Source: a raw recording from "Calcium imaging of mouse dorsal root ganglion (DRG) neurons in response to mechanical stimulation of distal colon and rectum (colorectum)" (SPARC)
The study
The authors keep ganglia connected to the excised colorectum, stimulate it mechanically and then chemically, and image sensory neurons to characterise colorectal afferents and locate them among spinal levels.

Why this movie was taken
It is one of many recordings collected across ganglia, layers and stimuli, not chosen for what it shows. It films an L1 DRG of a male mouse (25.8 weeks, saline group), live ex vivo, widefield. VGLUT2 sensory neurons express GCaMP6f, brighter when calcium rises. Only a small share of a ganglion's neurons serve the colon. The stimulus, inferred from the file name, is probably graded distension (steps from 15 to 60 mmHg); onset times are not recorded. Top: fluorescence as deposited, reduced in size. Bottom: same field, aligned, each spot's rise over baseline relative to its surroundings (black none, white 4%), lightly smoothed in space and time. This panel hides field-wide changes; focus shifts, movement or debris can light it up, and rings or crescents there when tissue shifts are probably dust. 175 frames, one kept in 12 of 2100, span about 35 s (timed from this mouse's other recordings), so brief events can be missed. Scale not recorded.

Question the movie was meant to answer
Does calcium change in any neurons of this ganglion during the recording, and if so where and when?

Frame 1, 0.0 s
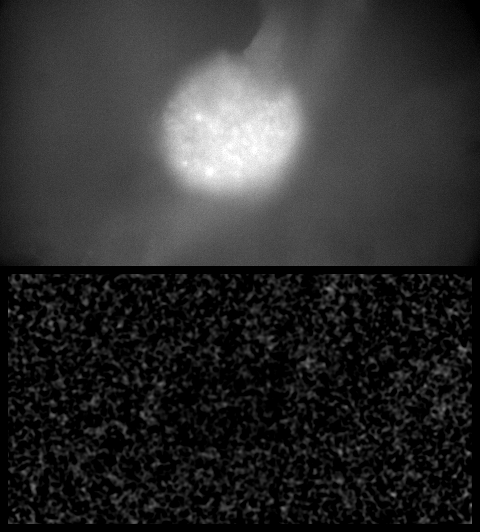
The L1 ganglion packs the cell bodies of pseudounipolar sensory neurons into a rounded mass, with pale nerve or root tissue leaving it on opposite sides; which end leads to the spinal cord cannot be told here. Each neuron sends one axon branch to the periphery and another to the cord. In colonic afferents, stretch of the gut wall opens mechanosensitive channels in the endings, and sufficient depolarisation fires action potentials. When spikes invade the soma, voltage-gated calcium channels open and calcium binds GCaMP6f, which brightens within a fraction of a second and fades more slowly as calcium is cleared. The experiment, probably graded distension, asks which somata are driven by the colorectum; at L1 these should be few, scattered among neurons serving other targets.

At this moment the ganglion appears quiet. Its crowded somata glow at rest, and a few stand out as brighter points, which could reflect more indicator, higher resting calcium, shallower position or autofluorescence; brightness alone does not show firing. The change map holds only fine noise, even dimmer over the ganglion, with no soma-sized rise. A faint patch near the ganglion's margin is no stronger than patches outside the tissue, so I would not read it as activity.

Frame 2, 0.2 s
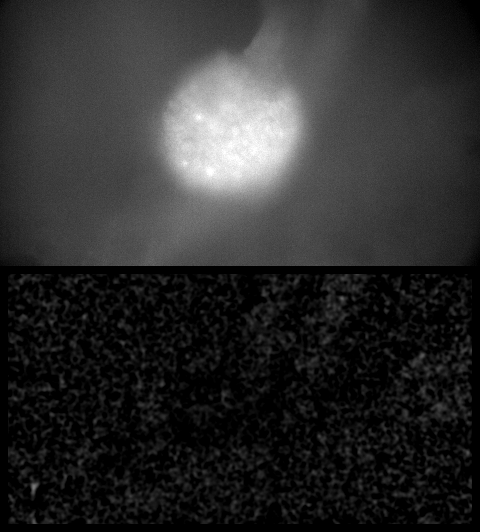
The ganglion's neurons stay quiet across this 0.2 s step: no soma shows a calcium rise that stands clear of the background flicker. GCaMP6f brightens quickly enough that a burst of spikes invading a soma could already show within this interval, so the imaged neurons probably did not fire strongly here. A single spike, or firing in cells deep in the ganglion, could still go undetected in widefield.

Inside the ganglion, a faint streak and a thin arc are barely above the noise and do not have the rounded outline of a soma; I would count them as a response only if they strengthen and persist in the same place. The faint patch at the margin has faded, which supports reading it as noise. The strongest spot lies well outside the ganglion, where there are no sensory cell bodies, so it is probably a speck of dust or debris. The same few somata remain bright, consistent with a steady resting difference.

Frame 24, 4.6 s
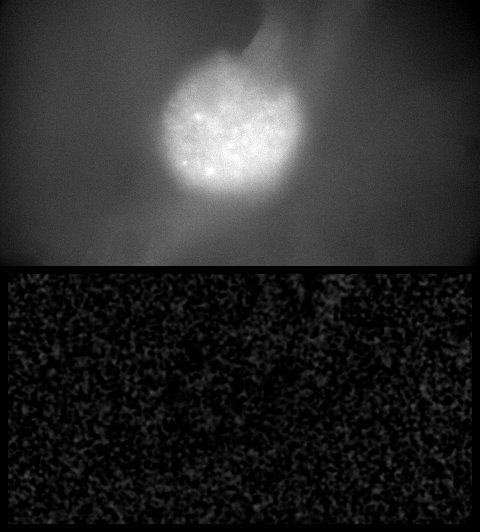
One neuron, slightly off-centre in the ganglion, has probably fired and fallen silent again. A compact, soma-sized calcium rise appears at 0.6 s, reaches about 2% above baseline at 0.8 s, dips near 1.5 s, swells again around 2.0 s and is lost by 3.0 s. Two small surges at one fixed place suit two short groups of spikes, each loading the soma with calcium that pumps and mitochondria then clear. The streak and arc near it fade sooner and never become soma-shaped, so they are not a response. No other soma rises.

The faint, diffuse lift along the nerve or root tissue weakens by 4.6 s, together with a patch and a fixed speck beyond the ganglion where no neurons are expected. At that moment the whole field starts to dim, more in the surroundings than in the ganglion, so a change in light or position explains it better than axonal calcium. Other recordings of this ganglion, under distension or fluid flow, dim at the same time after their start, so this is probably the stimulus switching on and disturbing the preparation. If so, the neuron's activity came before any stretch and was spontaneous.

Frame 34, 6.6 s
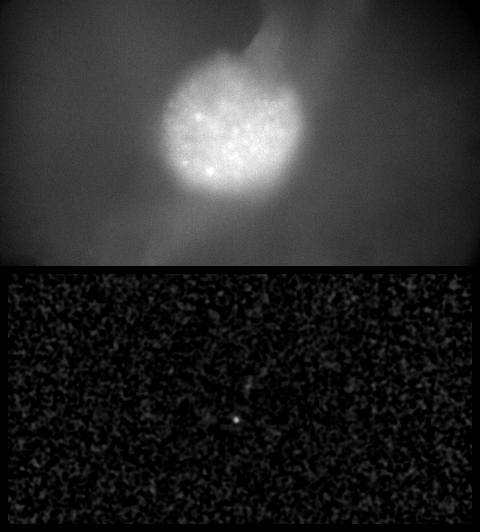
The neuron that stirred earlier, slightly off-centre in the ganglion, is probably firing again and harder. Its compact, roughly soma-sized calcium rise reappears at the same place between 4.4 and 5.0 s, holds there and climbs to almost 4% above baseline by 6.6 s. GCaMP6f from a single short burst would already be fading, so repeated spikes are probably loading the soma with calcium faster than it is cleared.

The rise begins as the whole field dims by about 6% outside the ganglion and 2% within it, and the tissue shifts slightly. That dimming probably marks the first distension step; a published protocol for this preparation uses 5 s steps of 15, 30, 45 and 60 mmHg (PMC6513768). A low-threshold stretch-sensitive afferent could begin firing here, but the cell was active before the step, so chance overlap with spontaneous firing is equally possible. The shift alone is a weak explanation, because it is over by 4.8 s while the soma goes on brightening, and bright resting somata show no matching rise.

A fainter, elongated rise nearer the middle flickers from about 5.6 s and is still present at 6.6 s; it is not yet a response. Other neurons stay quiet.

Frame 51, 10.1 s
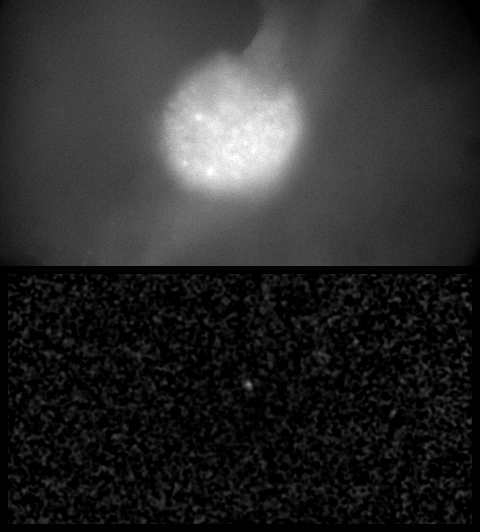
The first neuron has probably stopped firing, while a second is building up. The first soma's calcium peaks at about 4% at 6.8 s, halves in roughly 0.8 s and reaches the noise by about 8.2 s. This gradual decline is what GCaMP6f should show as spikes slow or stop and pumps and mitochondria clear the calcium, so no focus change is needed to explain it. The field stays dimmed until about 9.3 s, so the colon was probably still stretched when the cell fell silent. That suits adaptation to a held step, or a spontaneous burst that simply ended, better than slowly adapting discharge.

The faint elongated rise near the middle of the ganglion lingers at about 1-1.5% from 6.8 to 8.6 s, dipping near 8.4 s, then grows into a compact, soma-sized signal of about 2.4% at 10.1 s. This is probably a second neuron firing at an uneven rate, perhaps deeper. Its rise spans the return of field brightness at about 9.3 s, so it follows neither the start nor the end of the step closely. Because the two cells peak more than 3 s apart, movement of the whole ganglion is unlikely to explain both. Other neurons in view stay quiet.

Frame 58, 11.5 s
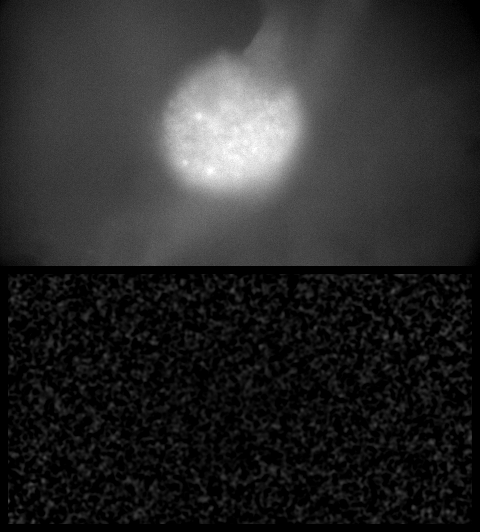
The second neuron's calcium is returning toward baseline, so its firing has probably slowed or stopped. Its soma-sized rise, near the middle of the ganglion, halves in place from 10.1 to about 10.9 s and lingers faintly, barely above the noise, through 11.5 s. A fade over about a second, without displacement, is what a small calcium load should give as pumps and mitochondria clear it and GCaMP6f releases it; the faint tail could be slow clearance or a few further spikes.

The fall begins before the field dims again at about 10.9 s, probably the start of a second distension step, so that disturbance did not cause it. Neither neuron brightens as this step begins, the first does not reactivate, and no third joins. An afferent driven by distension should answer a stronger step at least as well as a weaker one, so this silence favours spontaneous activity over a stretch response, although a delayed or adapting response is still possible.

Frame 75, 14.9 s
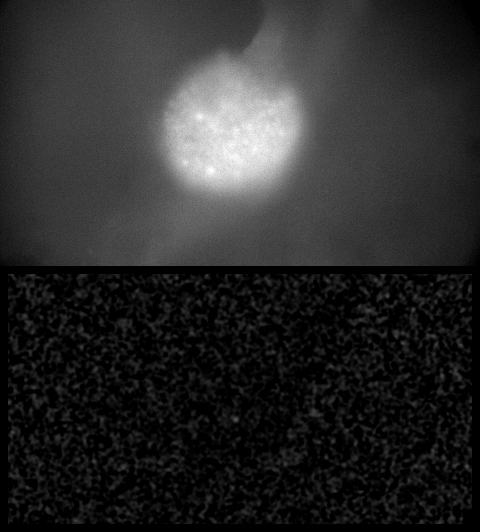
The two neurons that brightened earlier show only weak activity while the field stays dimmed, probably throughout a held second distension step. The second neuron's site flickers up to about 1% near 12.7-12.9 s and again near 14.3 s, each time for about half a second; a few spikes on a slowly emptying calcium load could do this, but both flickers are near the limit of the noise. The first neuron then begins a compact rise at its own place at about 14.5 s, reaching about 1.5% by 14.9 s, so it has probably started another small burst.

That burst starts more than 3 s after the step began, whereas stretch-sensitive endings usually fire most as pressure rises. Spontaneous firing therefore explains it better than the stretch itself. Faint patches along the ganglion's margin at 14.9 s fit the small position jitter that continues through this stretch; they do not share the soma's compact outline. No third neuron joins.

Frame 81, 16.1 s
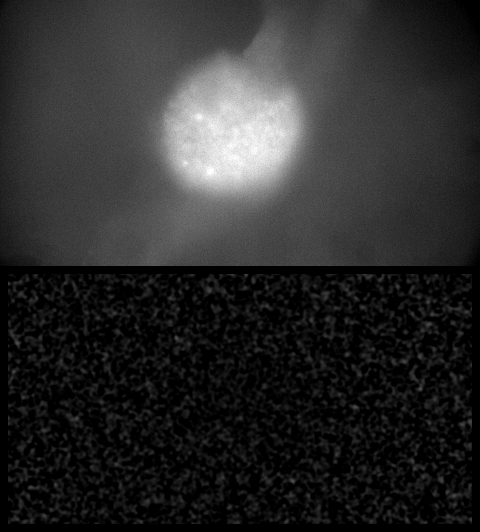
The first neuron completes a small calcium transient and falls quiet. Its rise, in exactly the place where it brightened before, peaks at about 1.6% near 15.1 s, declines steadily and is lost in the noise by 16.1 s. A soma firing a few spikes should look like this: a small calcium load enters, GCaMP6f brightens slightly, and the signal fades over about a second as pumps clear the calcium.

The rise is weak, but the recurrence at one soma-sized site makes a chance fluctuation unlikely. It has already been falling for several tenths of a second when the field brightens at about 15.9 s, probably as the distension is released, so neither the release nor its disturbance explains the transient.

The second neuron stays quiet, and no other soma shows a lasting rise, so there is still no sign of a shared, sustained response to distension.

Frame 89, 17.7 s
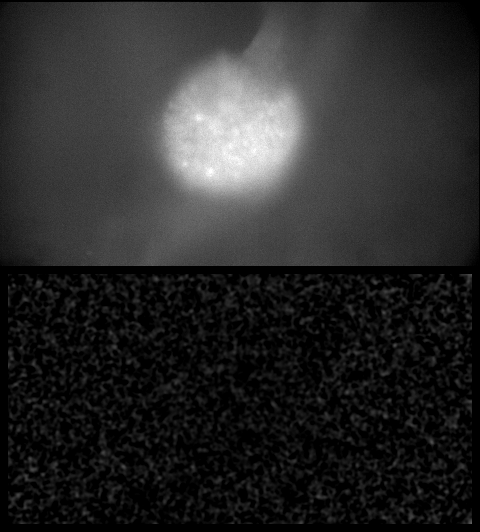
The ganglion's neurons stay quiet for these 1.6 s. No soma shows a calcium rise above the flicker, and neither of the two active neurons brightens again. The first last rose at about 15 s and the second flickered at about 14.3 s, so both are between episodes; any firing is probably too sparse to load the soma with visible calcium.

Between about 17.3 and 17.7 s the field dims and the ganglion moves slightly, as it did twice before, probably because a third and stronger distension step begins. No soma-sized signal appears with it. A disturbance of this kind therefore need not mimic a neuronal response, which favours calcium over movement for the earlier episodes. It also weakens the idea that the first neuron responds to the onset of stretch, since its strong rise at the first step is not repeated here.

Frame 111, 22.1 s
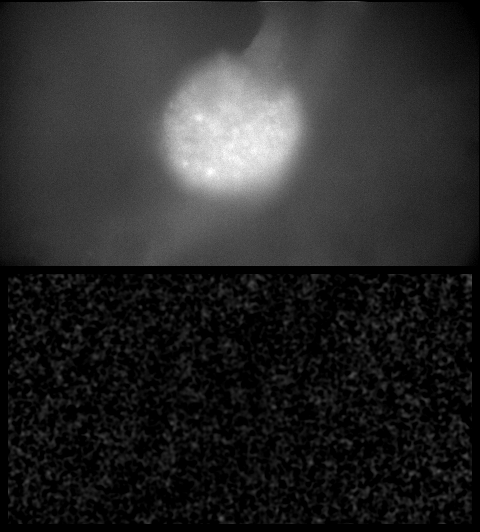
The ganglion's neurons stay quiet for another 4.4 s: no soma shows a compact calcium rise that holds its place. The first neuron has now been silent for about 6 s and the second for nearly 8 s. Their episodes so far have been irregular in spacing and size, which suits occasional spontaneous bursts. A transient shorter than about 0.2 s of recording time, or a single spike, could still be missed.

The field remains dimmed throughout, so the colon is probably being held at the third distension step, around 45 mmHg if the usual order applies. In lumbosacral ganglia, low-threshold colorectal afferents respond at all four pressures and high-threshold ones at 30 mmHg and above (PMC6513768). A neuron that brightened at the lowest step but is silent here fits neither pattern. The same few somata remain bright at rest, so lost focus or bleaching of the indicator does not explain the silence, and the stretch is not visibly recruiting other neurons in view.

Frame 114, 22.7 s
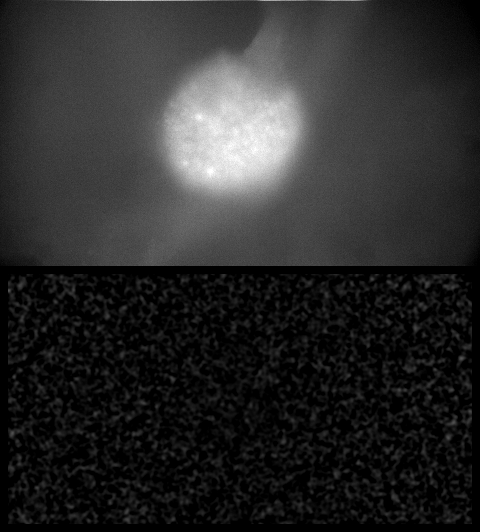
The ganglion's neurons stay quiet across these 0.6 s. No soma shows a compact calcium rise, and what flickers over the ganglion changes place from frame to frame and is no stronger than the flicker outside it, where there are no sensory cell bodies. Neither neuron that brightened earlier becomes active again.

The whole field brightens by about 2% from about 22.3 s, ganglion and surroundings together, probably because the third distension step is released. A change shared with tissue that holds no somata is not calcium. No neuron answers the release, so there is no sign of an off-response in well-focused cells, while isolated spikes or firing in deep cells could still be missed.

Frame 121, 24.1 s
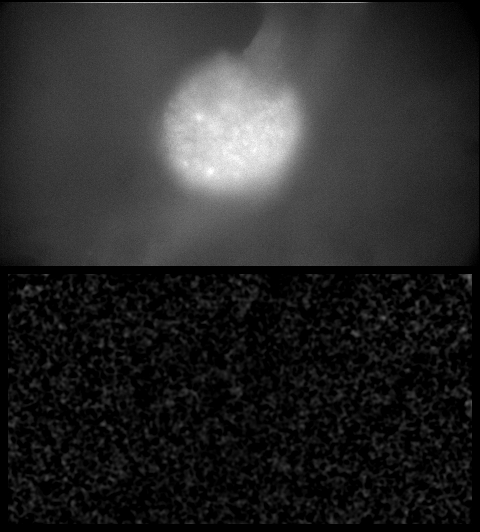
The ganglion's neurons stay quiet for these 1.4 s. No soma gains a compact calcium rise, and neither neuron that brightened earlier reactivates, so no strong burst is loading a well-focused cell body with calcium.

At about 23.9-24.1 s the ganglion dims by nearly 3%, and faint patches appear beside the nerve or root tissue, near the middle of the ganglion and well outside it, where there are no sensory cell bodies. Because they arise together and the patches outside are as strong as those inside, movement or a light change explains them better than calcium in axons or somata.

This is the fourth such disturbance, and they recur every 6.5 s, so it probably marks the start of the fourth and strongest distension step, about 60 mmHg if the usual order applies. No neuron in view brightens at its onset, though a response may take a few tenths of a second to show.

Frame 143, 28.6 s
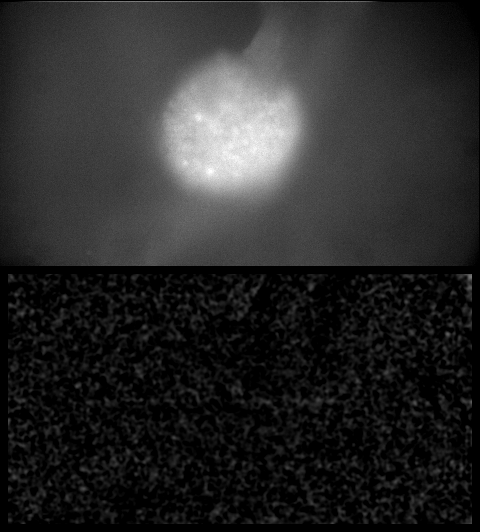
The ganglion's neurons give no clear response during these 4.5 s, although the field stays dimmed and the colon is probably held at the fourth and strongest distension step. The first neuron's site rises by only about 1% around 26.8-27.4 s and falls back. That could be a spike or two, but it comes about 3 s into the step and barely clears the noise while the field is jittering, so it remains a candidate. The second neuron stays silent, now for about 14 s.

A faint arc inside the ganglion, strongest near 27.0 s, lacks a soma's rounded outline. It appears with the displaced field, and an arc at the same place shows in another recording focused on a different layer, so it is probably dust on the optics. A weak streak beside the nerve or root tissue comes and goes along its edge, which suits slight movement better than calcium in axons.

Resting somata remain bright and distinct, so focus loss does not explain the silence. Strong distension is probably not driving sustained firing in well-focused cells of this layer.

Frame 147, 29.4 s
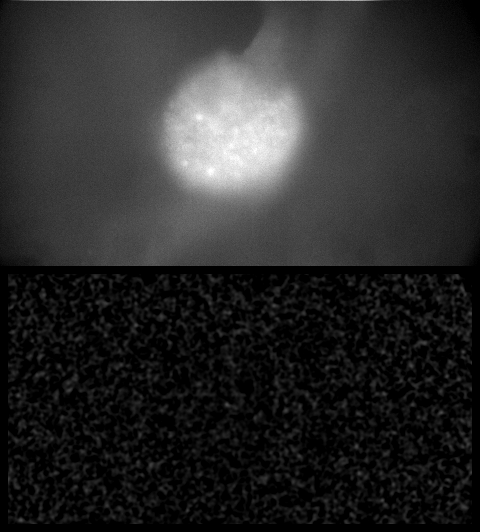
The ganglion's neurons stay quiet for these 0.8 s. No soma develops a compact calcium rise, and neither neuron that brightened earlier reactivates. The flicker over the ganglion is no stronger than in the surroundings, where there are no sensory cell bodies. A strong burst in a well-focused soma should have left a GCaMP6f signal in several successive frames, so silence, or only isolated spikes, is more likely here than a missed burst.

From about 29.0 s the ganglion brightens by about 2% and shifts slightly, ending a dimmed spell of about 5 s, so the fourth distension step has probably just been released. The weak streak along the edge of the nerve or root tissue fades at the same time with no soma changing alongside it, which fits movement rather than axonal calcium. No neuron in view answers the release.

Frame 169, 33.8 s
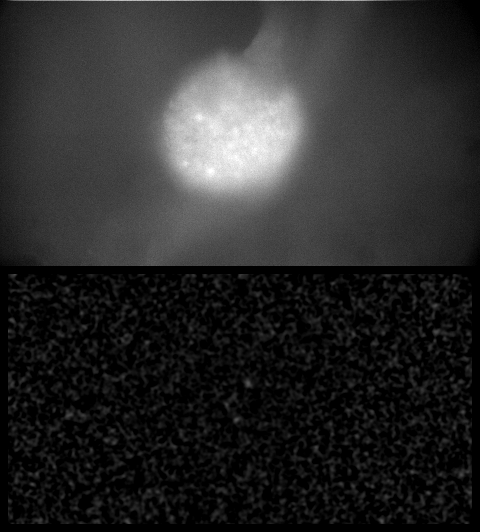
Both neurons that brightened earlier are probably becoming weakly active again, after the last distension step has apparently ended. The first neuron's site rises by about 1% for half a second near 30.6 s, then climbs from about 32 s to about 1.6% at 33.8 s. The second neuron's site, near the middle of the ganglion, rises from about 31.2 s and stays at about 1.3-1.5% from 32.2 to 33.8 s. Each rise sits exactly where that cell brightened before. Holding one place for more than a second suits a soma fired at a low rate, which adds calcium slightly faster than pumps clear it.

Both signals are well below the cells' earlier peaks, and each frame alone is near the noise; the recurrence and persistence make calcium more likely than chance. The field is steady in brightness and position here, which argues against tissue shift, though a small focus change remains possible. With no stimulus apparently running, late recruitment by distension is unlikely, and spontaneous firing fits better.

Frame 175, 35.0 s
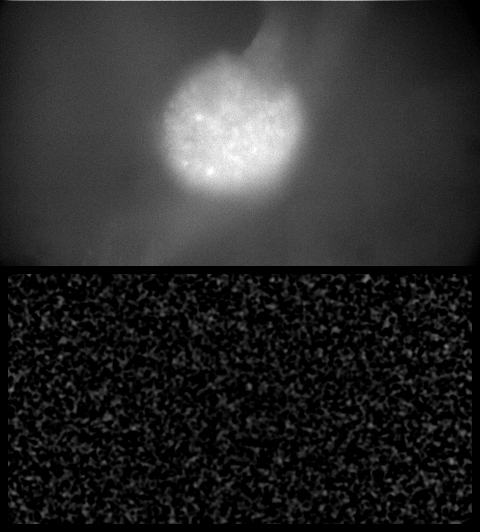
The second neuron's weak activity continues to the end, while the first neuron fades. The first soma holds about 1.5% until 34.2 s and is lost in the noise by 34.6 s. The second dips at 34.2-34.4 s, then returns in the same place from 34.6 s onward at about 1.2-1.5%, so low-rate firing is probably still going on. The two separate in this last second, which makes a shared focus change a weaker explanation. The stronger flicker at 35.0 s covers the whole field, including areas without neurons, so it is probably an effect of smoothing at the recording's end.

Over the recording, two neurons probably showed repeated calcium episodes: the first at 0.6-2.6, 4.6-8 and 14.5-16 s and weakly at 32-34.4 s, the second from about 5.6 to 11 s with a faint tail, and from about 31.5 s. The field's dimming suggests four distension steps between about 4.4 and 29 s. Neither cell followed them, and both were quiet through most of the two strongest, so spontaneous activity explains them better than coding of colonic stretch.

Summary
DRG neurons relay gut-wall stretch to the spinal cord. Distension opens mechanosensitive channels in colonic endings, and spikes that invade the soma admit calcium through voltage-gated channels, brightening GCaMP6f until the calcium is cleared. In this L1 ganglion most neurons in view stayed quiet for 35 s, as expected if few serve the colon. Two probably fired repeatedly. One, slightly off-centre, rose about 2% at 0.6-2.6 s, about 4% at 4.6-8 s (peak 6.8 s), about 1.6% at 14.5-16 s, and weakly at 32-34.4 s. The other, near the middle, rose from about 5.6 s, peaked at about 2.4% at 10.1 s, faded with a faint tail, and was weakly active again from about 31.5 s to the end. The field dimmed four times for about 5 s, from about 4.4, 10.9, 17.3 and 23.9 s, probably marking four distension steps. No neuron in view clearly followed all of them.

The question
Largely answered. Calcium probably rose in two neurons, at the times above, each at a fixed, soma-sized place. Their peaks differ in time and the first cell went on rising after the field had settled, so movement is a poor explanation; the late rises are weaker and less certain. The stimulus times are inferred, but the pattern matches the published 5 s steps of 15, 30, 45 and 60 mmHg (PMC6513768), recurs in another distension recording of this ganglion, and is replaced by one long dimming during fluid flow. The first cell's largest rise began with the first step, yet it was active before any step and was quiet or nearly so during the two strongest. The second kept to no step. Spontaneous firing is therefore more likely than a distension response. Single spikes, deep cells, field-wide changes and the brightest soma, which is clipped at the recording's maximum, cannot be judged.

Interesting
1. Both sites also brighten in a fluid-flow recording of the same layer, the first of them before that stimulus begins. These may be spontaneously active neurons, serving the colon or another target. Confidence is moderate for the recurrence, low for the meaning. Test: record without stimulation, then block sodium channels.

2. Neither active neuron is among the brightest resting somata; both are slightly dimmer than their immediate surroundings. Resting brightness may reflect indicator level, depth or autofluorescence rather than excitability. Confidence is moderate for the positions, low for the meaning, with two cells. Test: compare resting brightness with responses to axonal stimulation across many neurons.

3. The first cell's strongest rise started with the first probable step, and stronger steps did not repeat it. This could be chance, or an afferent that adapts or desensitises after the first stretch. Confidence is low. Test: record pressure with every frame, repeat the series in changed order, and check whether the rise follows the first step or its pressure.

